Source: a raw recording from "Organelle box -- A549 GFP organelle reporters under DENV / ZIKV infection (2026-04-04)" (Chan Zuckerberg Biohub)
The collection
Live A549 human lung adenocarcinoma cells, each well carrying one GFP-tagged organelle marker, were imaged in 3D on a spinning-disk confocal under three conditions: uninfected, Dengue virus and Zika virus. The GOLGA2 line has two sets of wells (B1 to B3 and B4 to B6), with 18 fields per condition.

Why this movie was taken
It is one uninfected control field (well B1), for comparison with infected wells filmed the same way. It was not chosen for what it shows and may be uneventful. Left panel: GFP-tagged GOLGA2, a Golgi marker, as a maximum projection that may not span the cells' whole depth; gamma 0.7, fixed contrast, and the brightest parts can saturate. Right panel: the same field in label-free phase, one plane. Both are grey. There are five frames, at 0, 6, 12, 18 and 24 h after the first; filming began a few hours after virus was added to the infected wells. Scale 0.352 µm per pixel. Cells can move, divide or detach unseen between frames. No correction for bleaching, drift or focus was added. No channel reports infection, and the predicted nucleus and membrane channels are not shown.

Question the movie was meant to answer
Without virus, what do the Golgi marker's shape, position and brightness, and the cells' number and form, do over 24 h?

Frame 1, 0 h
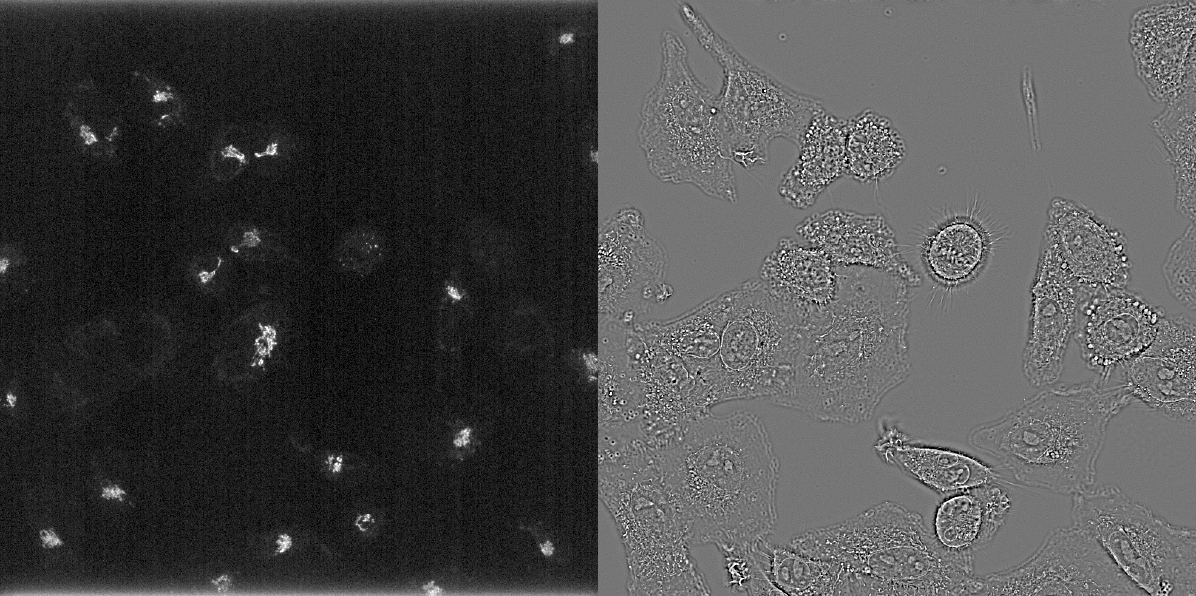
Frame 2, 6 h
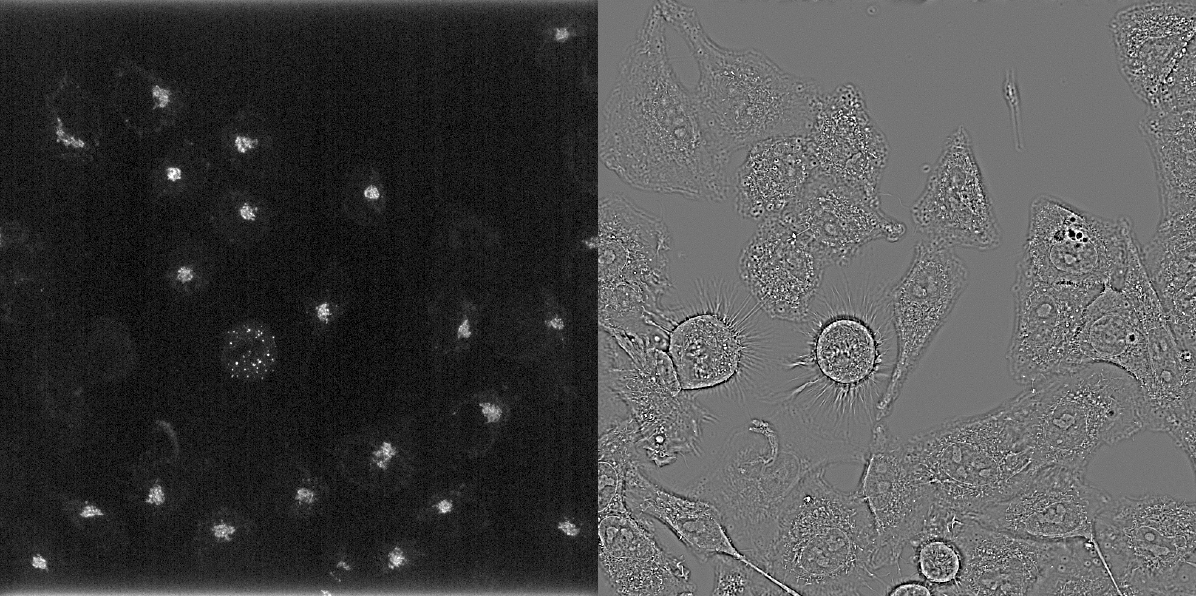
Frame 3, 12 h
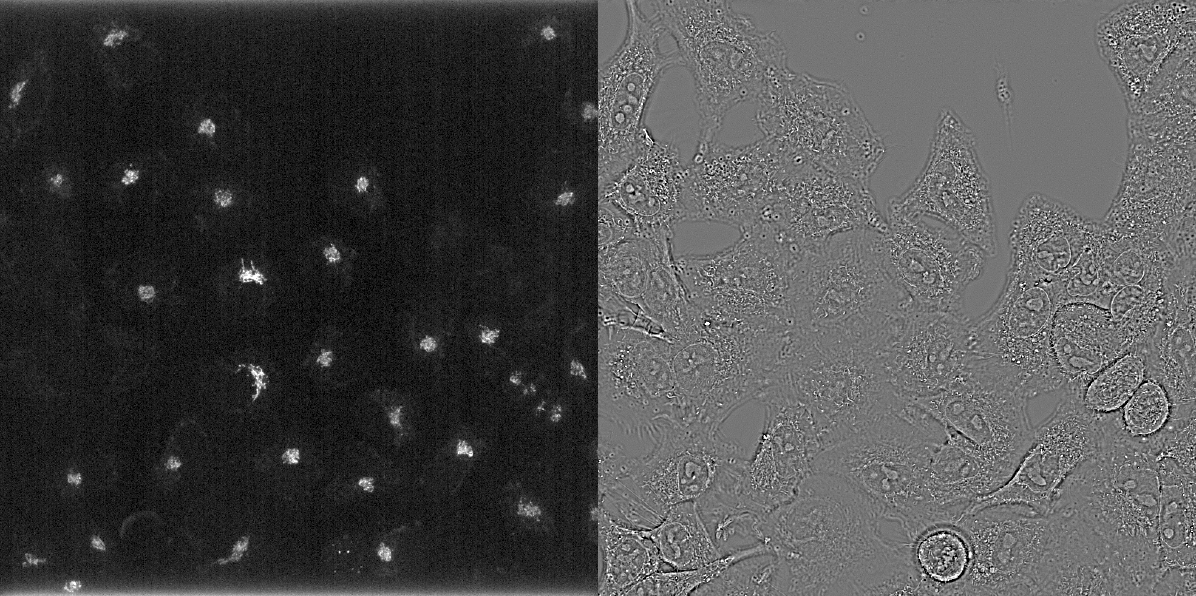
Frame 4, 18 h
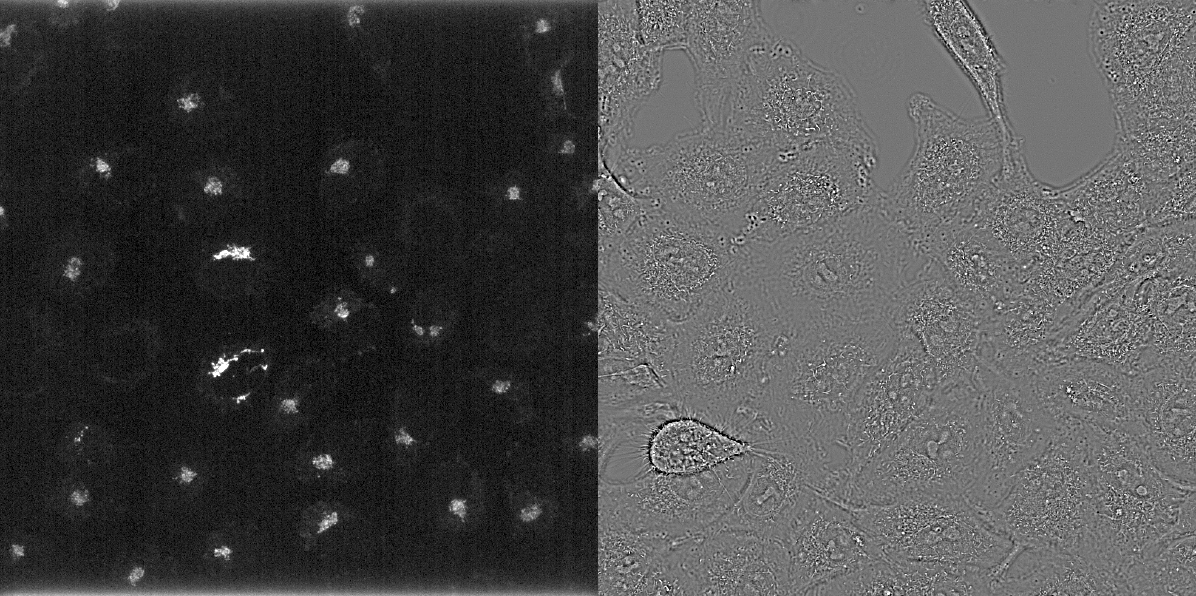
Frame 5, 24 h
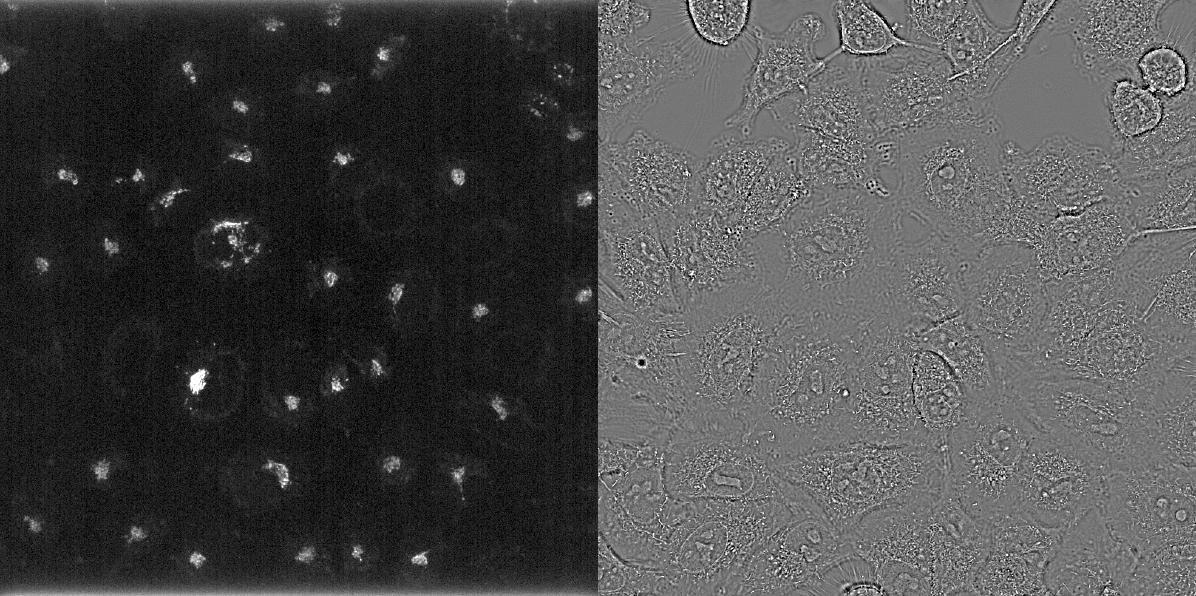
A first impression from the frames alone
Extended Golgi form recurs in both probable daughters after mitotic dispersal. Seen: a flat cell has the field's most extended GOLGA2 ribbon. A round cell with dozens of puncta then occupies its site. At 12 h two flat neighbours there both carry bright extended ribbons. Known: the Golgi is dismantled in mitosis, and in RPE1 cells it is compact in G1 and spreads later. Inference: daughters at most 6 h old should be compact, so something besides cycle stage (ploidy, cell size, tag level) may be inherited and set Golgi form. The link between frames is by position only.

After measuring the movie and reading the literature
Bright Golgi in both probable daughter cells
In one probable division, a large flat cell with an unusually bright, spread-out Golgi was replaced by two neighbours that also had unusually bright Golgi, but their Golgi were no longer than those of other bright cells when first seen and differed in shape from each other by the last frame.

Three tests needed for the causal claim cannot be run here: dense lineage imaging, DNA content, and an untagged Golgi marker. A fourth, brightness-matched sister pairs, found no case. The finding therefore rests on one probable division.

Cells dismantle the Golgi to divide and rebuild it in each daughter. The first reader saw a cell with a long Golgi apparently give two daughters with long Golgi, and suggested that something inherited sets Golgi form.

The sequence is there. At 0 h a large flat cell has the brightest and largest Golgi of 14 objects. At 6 h a round cell with retraction fibres and scattered GFP puncta fills its site; at 12 h two flat neighbours flank it. They are the two brightest Golgi in 3 of 3 later frames, well ahead of the third, while the field median falls. Sisterhood is inferred, about 85%.

The shape claim is weaker. At 12 h the two measure 9.1 and 11.9 µm, against 15.1 for the mother and a median of 6.7, and rank only 8th and 6th of 27 in raw length. They are longer than most other young daughters: all 8 at four of six threshold or clipping settings, 7 of 8 at the other two. Those comparators are all dim. Against bright Golgi the daughters are ordinary: 17 other bright objects have a median length of 9.6 µm and 9 of 17 reach 9 µm, compared with 74 of 392 dimmer ones. By 24 h the pair differs, one scattered around its nucleus and one compact. The first reader's window stopped at 18 h.

So high labelled signal is shared; a shared form is seen only briefly. Most likely a large GFP-bright cell passed its high tag level, large Golgi, or both to its daughters. These are not separable with one tagged marker. Polyploidy is untested; the mitotic diameter, about 23 µm, lies within the range of 11 others.

The maximum projection may miss depth and can make a tilted ribbon look compact or long, so part of the shape difference may be geometry. Measured length at 18-24 h also depends on threshold. Clipping reduces the brightness contrast, so it did not create it. A neighbour-similarity test found no effect, but neighbours are not known sisters.

The record has no paper. The nearest study opened, PMC7290758, finds RPE1 Golgi compact in G1 and spreading in S phase; PMC6471639 describes Golgi growth in G1. What is left is one unreplicated example, absent in 3 of 3 other uninfected movies, and useful only as a prompt for a tag-matched sister comparison.

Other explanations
1. Inherited determinant of Golgi FORM (ploidy, centrosomes, size) independent of tag level: 10%. For: large flat cells. Against: shapes diverge by 24 h; 12 h lengths typical of bright cells; mitotic diameter about 22.9 µm is inside the 15.8-24.6 µm of 11 other round cells, several fits imperfect. DNA untested.
2. Fast G1, daughters already in S by 12 h: about 10%; untested. Against: control RPE1 daughters have lower Golgi spread at 5 h than acentrosomal ones.
3. Golgi not yet gathered after division: under 5%. Adjacent 0 h pairs have threads pointing at each other, but the target pair is still long at 18 h.
4. Unrelated cells moved in: about 10%. Against: no measured Golgi in the field at 6 h exceeds 102; cells outside the field remain possible.
5. Display, projection or threshold artefact as the whole explanation: under 5%. The maximum projection can turn a tilted or stacked ribbon into a compact one, or the reverse, and may miss depth; this could produce part of the shape difference, including the 24 h divergence. Clipping cannot create the brightness ranking (it reduces it); lowering the clip to 0.5 leaves lengths of 9.5-12.6 µm at 12 h.

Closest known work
Nearest opened: PMC7290758 (passages), RPE1: Golgi compact in G1, spreads around the nucleus in S/G2; acentrosomal daughters spread early at 5 h. Same: early spreading in some daughters. Differs: other cell line, centrosome removal, no mother-daughter comparison of extent in the passages read.
PMC6471639 (passages): Golgi grows with cell size from late G1; GOLGA2 mRNA rises in G1. Same: GOLGA2 signal rises after division. Differs: population data, no lineages.
PMC6199859 (passages): drug-induced polyploid giant A549 cells that can resume division; no Golgi passage returned.
Not opened, search text only: PMC7160038 (overexpressed GM130 droplets); PMC4679863 and PMC6664238 (mitotic Golgi inheritance reviews).
Left as new: only a single anecdote of similar marker brightness in a probable sister pair. Searches in checks found no direct report, which is weak evidence of absence.

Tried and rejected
First ellipse fit to round cells missed the target; refit usable for it but imperfect for others. Nuclear size from haze: too faint. Neighbour similarity in 122 mutual nearest pairs: no effect (signal p=0.17, length p=0.11; target excluded, 120 pairs: p=0.11 and 0.085); neighbours are not known sisters. One comparator daughter near an edge was unmatched (66 px) and excluded; two adjacent mitoses share a matched daughter. One dim comparator had solidity 0.43, lower than the target daughters at 12 h (0.73, 0.62), so low solidity is not specific to them. The earlier 14-of-22 bright fraction included merges and is replaced by 9 of 17. A check ended in an error after its main output; the missing ranks are in a check.

